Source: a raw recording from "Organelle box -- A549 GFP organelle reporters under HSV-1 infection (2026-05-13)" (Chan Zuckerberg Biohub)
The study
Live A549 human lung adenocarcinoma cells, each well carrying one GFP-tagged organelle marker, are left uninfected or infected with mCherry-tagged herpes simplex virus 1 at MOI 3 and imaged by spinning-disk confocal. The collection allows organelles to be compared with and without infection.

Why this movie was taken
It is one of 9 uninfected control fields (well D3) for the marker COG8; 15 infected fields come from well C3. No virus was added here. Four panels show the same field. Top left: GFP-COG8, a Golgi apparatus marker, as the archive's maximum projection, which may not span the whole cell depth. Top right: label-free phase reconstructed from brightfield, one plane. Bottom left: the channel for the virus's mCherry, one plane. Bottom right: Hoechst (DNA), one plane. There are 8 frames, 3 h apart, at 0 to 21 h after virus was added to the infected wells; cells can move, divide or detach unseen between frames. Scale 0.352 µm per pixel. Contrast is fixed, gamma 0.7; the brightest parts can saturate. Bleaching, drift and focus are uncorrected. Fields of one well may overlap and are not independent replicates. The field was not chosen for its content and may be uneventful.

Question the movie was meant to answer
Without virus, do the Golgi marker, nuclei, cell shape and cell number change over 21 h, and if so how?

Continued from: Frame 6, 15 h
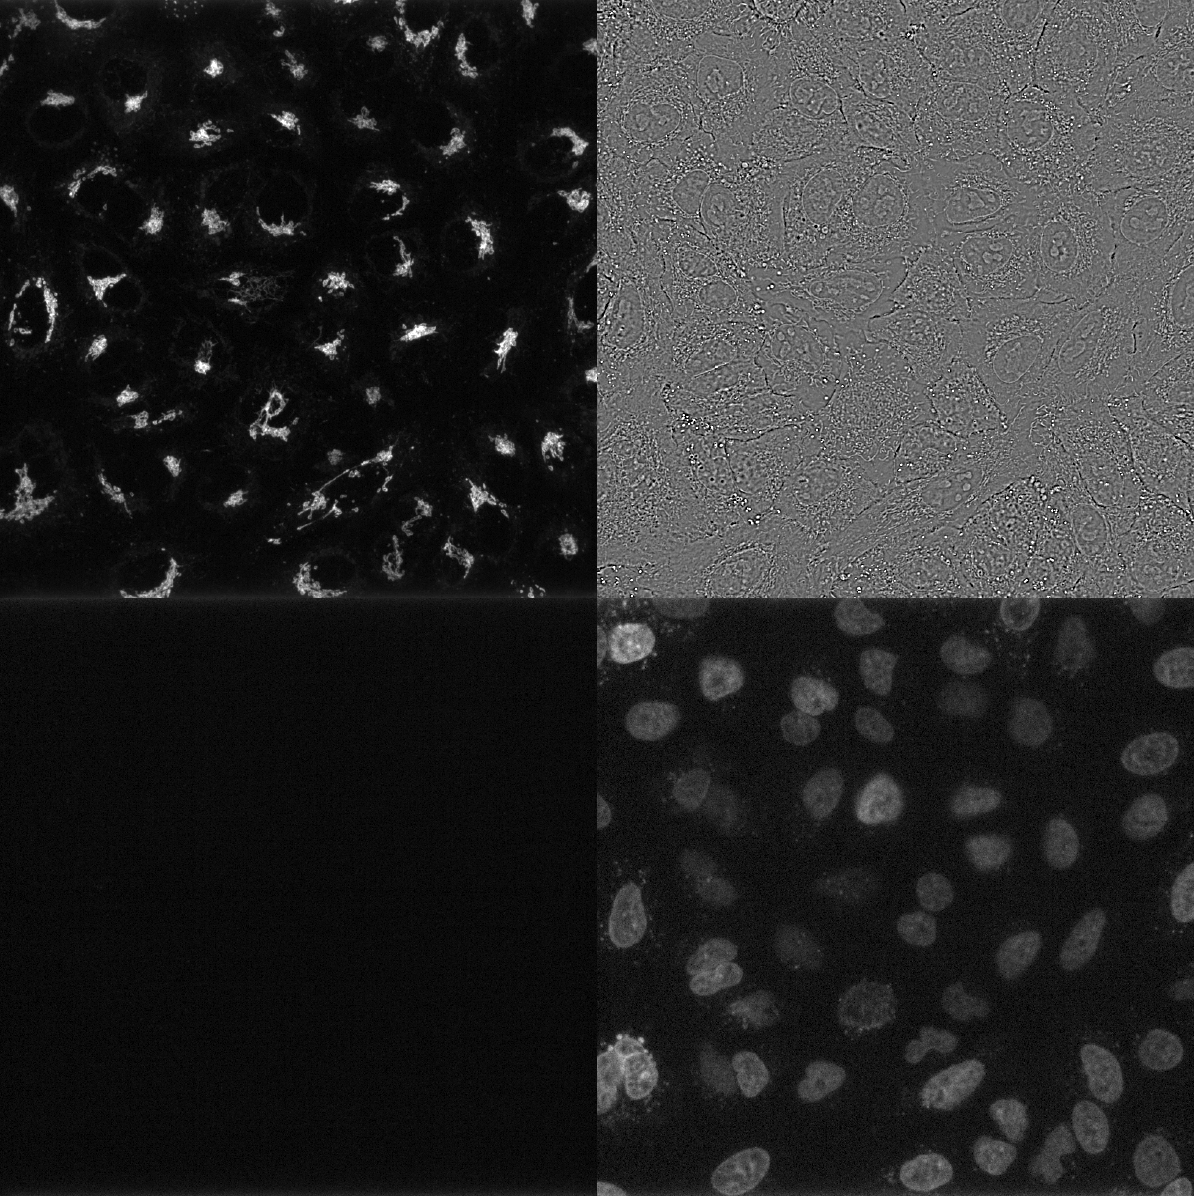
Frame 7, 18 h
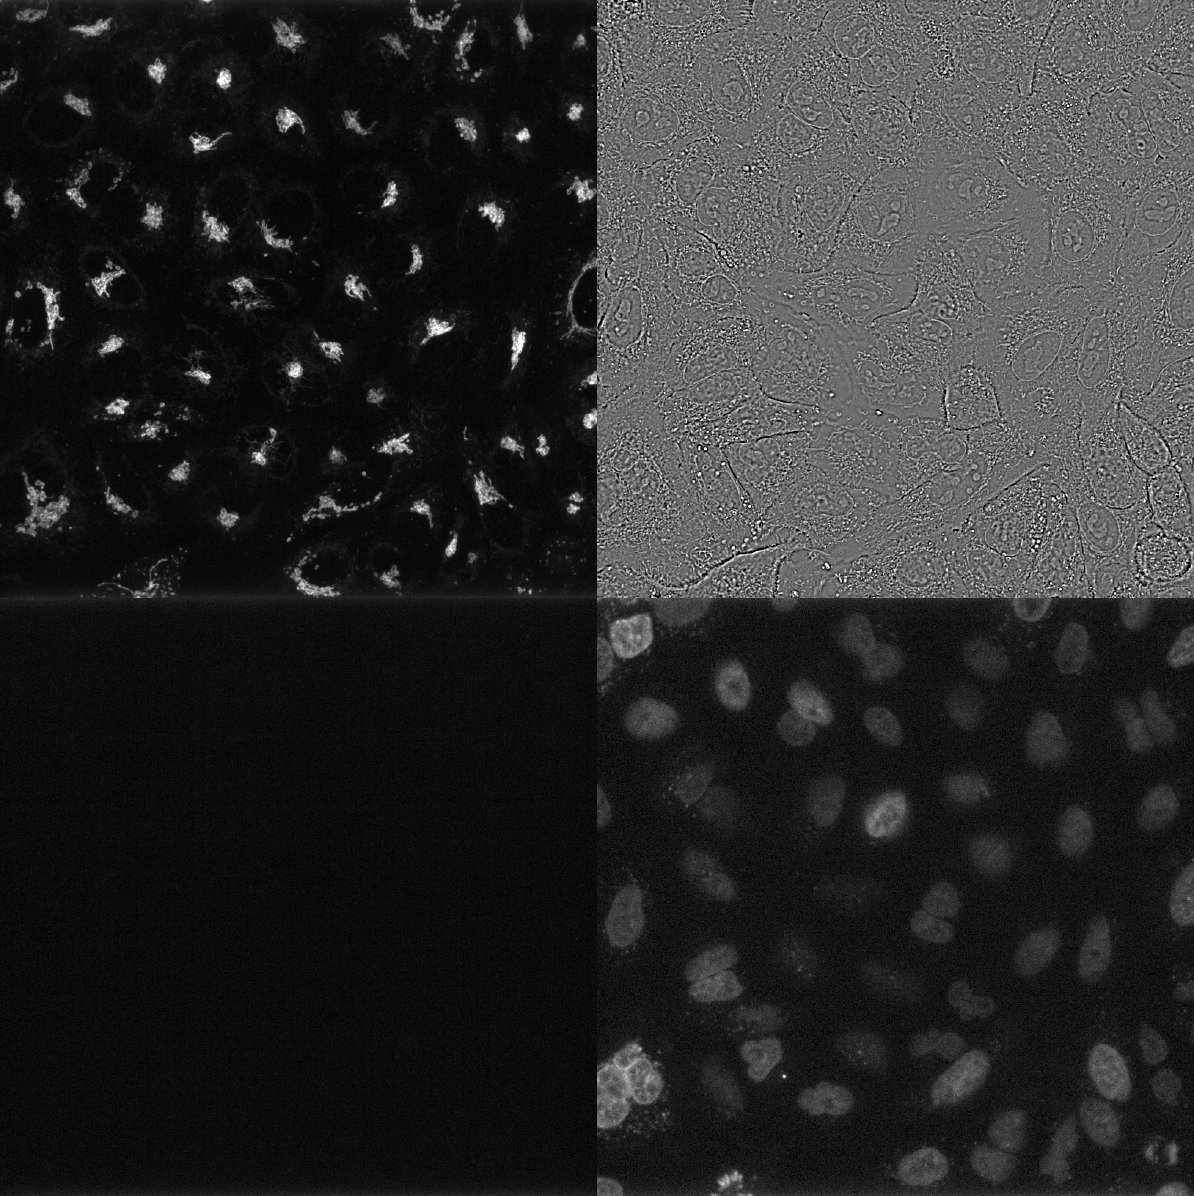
Mitosis is still turning over Golgi ribbons in the nearly confluent sheet, and this frame catches two stages of it. Near the lower-right corner, a rounded cell has chromosomes in two parallel plates, so it is in anaphase or early telophase, and its compact COG8 knot has become a haze with fine puncta. At the bottom edge, a nucleus that was a smooth oval now has spiky condensed chromatin, probably prometaphase. Its COG8 crescent is breaking into scattered puncta, but long threads remain, so ribbon disassembly is probably incomplete.

The lower-centre cell with bright COG8 loops and coarse chromatin has become two dim nuclei, each with a Golgi knot, one of them radiating clear fine tubules, perhaps a ribbon rebuilding along microtubules. Its loops therefore came shortly before division. The two sisters left of centre still have one nucleus each: one keeps its knot, and the other's lace has partly gathered. Their opening was reversible and followed a division instead of preceding one, so COG8 shape alone does not give cell-cycle stage.

Two nuclei near the right edge have probably divided too. mCherry stays empty.

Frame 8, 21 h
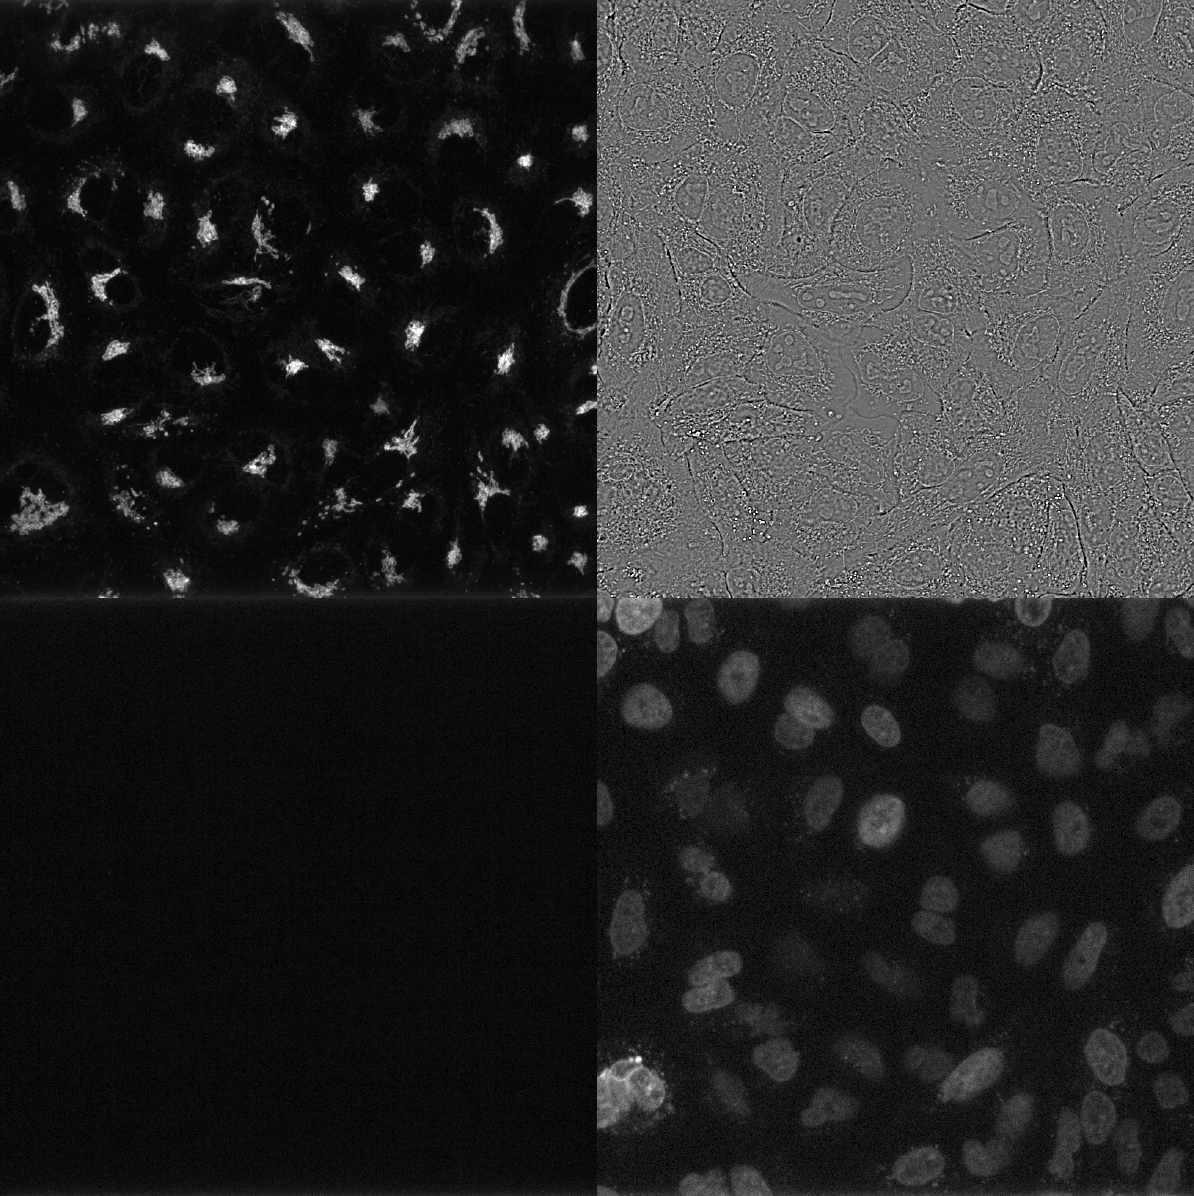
Both mitoses caught at 18 h have finished, and their Golgi have reassembled. Near the lower-right corner, the separating chromosome plates have become two interphase nuclei, each with a COG8 knot in place of the haze. At the bottom edge, the spiky prometaphase chromatin has given way to two smooth nuclei, and one daughter's scattered puncta and threads are now a compact knot. COG probably returns as stacks rebuild and dynein gathers them. At the upper left edge, a large nucleus cupped by a COG8 crescent has probably divided as well: two smaller nuclei stand in its place, with COG8 still in a broken string of clusters beside them, perhaps ribbons not yet fully gathered.

Ribbons in undivided cells keep remodelling. A knot at right centre has opened into a crescent, the central lacy Golgi has gathered into a thin bar, and another central crescent has loosened into detached pieces around its nucleus; its nuclear outline is larger than at 18 h but close to that at 15 h, so its cell-cycle stage is uncertain. Two lower Golgi have become more punctate without condensed chromatin nearby, so some dispersal occurs outside mitosis, from stretching or stress.

Over 21 h without virus, cells multiplied and filled most of the open substrate, while COG8 stayed largely perinuclear outside mitosis. mCherry stays empty.

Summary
Uninfected A549 cells grew from separate islands into a nearly continuous sheet, and observed mitoses dismantled and rebuilt the Golgi. At 0 h, most cells held COG8 in one compact knot or crescent beside the nucleus. In other mammalian cells, dynein gathers Golgi membrane near the centrosome (PMC8834581), while COG tethers vesicles that recycle glycosylation enzymes (PMC4935880); this movie shows only where COG8 is. Cells spread and divided into the gaps: bare substrate fell from about 18% of the field at 0 h to 10, 6 and 2% at 3, 6 and 9 h, a sliver at 12 h and essentially none at 15 h.

Mitosis was caught at 6 h and again at 18 h. In rounded cells, chromosomes condensed or separated while COG8 dispersed into haze and puncta; a flat cell at 6 h already had COG8 clustered between two condensed DNA masses. At 9 and 21 h, daughter nuclei had clustered COG8 again, so reassembly took under 3 h. Many other divisions passed unseen between frames, from the first interval on, with a burst of six by 12 h. Interphase ribbons also opened into rings, lace or threads, both before and after division. One pyknotic body, seen from 3 h, moved out across the upper edge by 12 h.

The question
Partly answered. Without virus, cell number rose: visible nuclei went from about 37 at 0 h to roughly 65–70 at 21 h by eye. At least 21 probable divisions account for most of this; cells could also cross the field edge. A second field of the same well rose similarly. Crowding gave smaller, closer neighbours and closed the gaps; small smooth patches near the centre at 21 h keep more texture than bare substrate did, so thin lamellae are likelier than reopened gaps. Nuclei stayed mostly oval, with lobing common after division. COG8 changed strongly but transiently at mitosis (6, 18 h) and otherwise stayed largely perinuclear. Bright COG8 covered a steady 3.5–3.8% of the field while nuclei nearly doubled, so its area per nucleus fell; smaller daughters, bleaching and focus could each contribute. The 3 h interval and single-plane Hoechst prevent firm rates. mCherry stayed at background throughout, whereas an infected field showed it from 6 to 9 h.

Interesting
1. Some sister Golgi lie on opposite outer sides of paired nuclei. Two pairs, one left of centre and one at centre, show this at 15 and 21 h. Daughters may inherit mirror-image polarity from their spindle poles. I am confident of the arrangement, less so of the cause. Imaging centrosomes every few minutes through division would test it.

2. COG8 opened into lace, rings or loops before four central divisions, as expected if ribbons spread around the nucleus in S and G2 and compact in G1 (PMC7290758). Across the field, COG8 spanned a median of about 165° around nuclei in the frame before division and 120° in new daughters, with wide overlap. But two sisters born by 12 h showed lace that later gathered without another division, so opening also occurs early in interphase. Confidence is moderate. A FUCCI cell-cycle reporter and photobleaching of the ribbon would separate these states.

3. A lower-left cell probably has several nuclei: a bright Hoechst halo at 0 h gave way to a lobed body at 3 h and to nuclei with distinct outlines from 6 h, beside one broad COG8 mass. Failed cytokinesis, fusion or overlapping cells could explain it. Granular Hoechst signal also appears around more nuclei at 15 and 21 h, perhaps dye in lysosomes or DNA debris. LysoTracker, dye-free controls and membrane-labelled z-stacks would help.

